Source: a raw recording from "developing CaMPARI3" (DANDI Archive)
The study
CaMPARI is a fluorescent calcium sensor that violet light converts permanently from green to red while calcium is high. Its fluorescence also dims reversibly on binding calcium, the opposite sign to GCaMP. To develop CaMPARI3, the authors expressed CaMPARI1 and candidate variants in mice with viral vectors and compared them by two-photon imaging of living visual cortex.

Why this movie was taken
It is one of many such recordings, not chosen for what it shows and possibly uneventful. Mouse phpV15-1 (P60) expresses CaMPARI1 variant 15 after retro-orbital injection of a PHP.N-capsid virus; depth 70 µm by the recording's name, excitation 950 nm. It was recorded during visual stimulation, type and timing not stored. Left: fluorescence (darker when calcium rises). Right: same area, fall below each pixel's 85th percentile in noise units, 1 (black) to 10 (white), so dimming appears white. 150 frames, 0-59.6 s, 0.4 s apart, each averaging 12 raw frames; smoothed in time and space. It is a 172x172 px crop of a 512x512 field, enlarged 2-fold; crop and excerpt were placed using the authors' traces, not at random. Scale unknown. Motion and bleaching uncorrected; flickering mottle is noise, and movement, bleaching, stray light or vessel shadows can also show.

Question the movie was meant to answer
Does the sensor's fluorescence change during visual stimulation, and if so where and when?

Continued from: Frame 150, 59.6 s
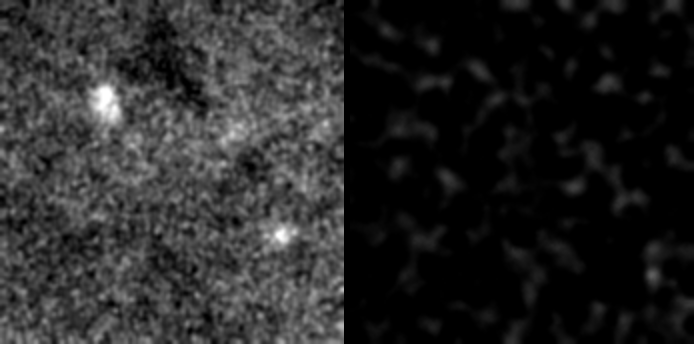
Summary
In superficial visual cortex, excited neurons admit calcium through voltage-gated channels and NMDA receptors. Calcium binding reversibly dims CaMPARI, and pumps and exchangers then restore its brightness. Here most signal is diffuse neuropil, with two compact bright structures, possibly somata, beside a probable vessel.

The stronger structure gives the best calcium candidate. From 20.4 s its whole body dims, losing more than two-fifths of its brightness above the neuropil by 21.2-22.0 s, then brightens in place until 25.2-26.0 s. The weaker structure brightens meanwhile. This happens once at that size; smaller dips of about a fifth to a quarter occur at about 0.8, 6.0, 9.2, 31.2 and 43.6 s.

The weaker structure is the second candidate. It loses about half its brightness above the neuropil at 4.4-6.4 s and recovers in place by 7.6 s, with a smaller dip at 36.8-37.6 s. The flickering outlines of both structures are no larger than noise, and the tissue slides by only a fraction of a cell's width, so movement is possible but not demonstrated.

The neuropil dims weakly and widely about fifteen times, 2-6 s apart, including at 4.4-6.0, 9.6, 15.2, 21.2, 27.6, 31.6, 34.8, 36.8, 38.8, 42.4-45.6, 47.2, 50.0 and 56 s. It recovers each time and ends as bright as it began, so bleaching did not dominate. The whole field dims together, including the unlabelled wedge, roughly in proportion to brightness, which favours a change in light or blood absorption over calcium alone.

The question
The movie answers this only partly. Fluorescence does change during the recording. The clearest change is in the stronger structure, which dims over its whole body from 20.4 s, is lowest at 21.2-22.0 s and recovers by about 25-26 s. Its onset within 1.2 s, slower recovery and independence from the neuropil and the weaker structure fit a calcium rise, and the surrounding fine detail stays sharp, so a shift of the whole plane is unlikely. One event still cannot exclude local movement. The weaker structure's 4.0-7.6 s dimming is less secure. The neuropil dimmings are weak, irregular and not specific to calcium; in other work gratings dimmed even calcium-insensitive GFP in this area through blood changes (PMC12119086). Related CaMPARI recordings used 4 s gratings with 4 or 8 s gaps (PMC9871923), which these intervals do not match, but the stimulus here is not stored. Without stimulus times, no change can be called visual. Because the excerpt was placed using the authors' traces, how often such events occur cannot be judged either.

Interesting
1. The stronger structure recovers with a time constant near 2.4 s after dimming within about 1.2 s. Purified CaMPARI1 releases calcium with a time constant near 3.4 s (PMC6202339), so slow unbinding could set much of this, with prolonged firing or slow extrusion as alternatives. I am confident of the time course, moderately so that calcium caused it. Simultaneous electrical recording, with a calcium-insensitive second fluorophore to reveal movement, would test this.

2. The whole field dims together at irregular intervals, often for 1-3 s, and the unlabelled wedge takes part. This could be vasomotion, blood volume or light, with any shared synaptic or neuromodulatory calcium signal hidden beneath. I am fairly sure the dimmings recur and are not purely neuropil calcium. Labelling plasma, tracking pupil and locomotion, and recording in darkness would help separate these.

3. The weaker structure swings between half its usual brightness at about 5 s and its brightest spells at 22-26 and 52 s, without a change of outline beyond noise. Calcium or slow, local changes of depth could do this. I am confident of the brightness changes, not of their cause. Fast volumetric imaging with a structural marker and respiration and locomotion records would test it.

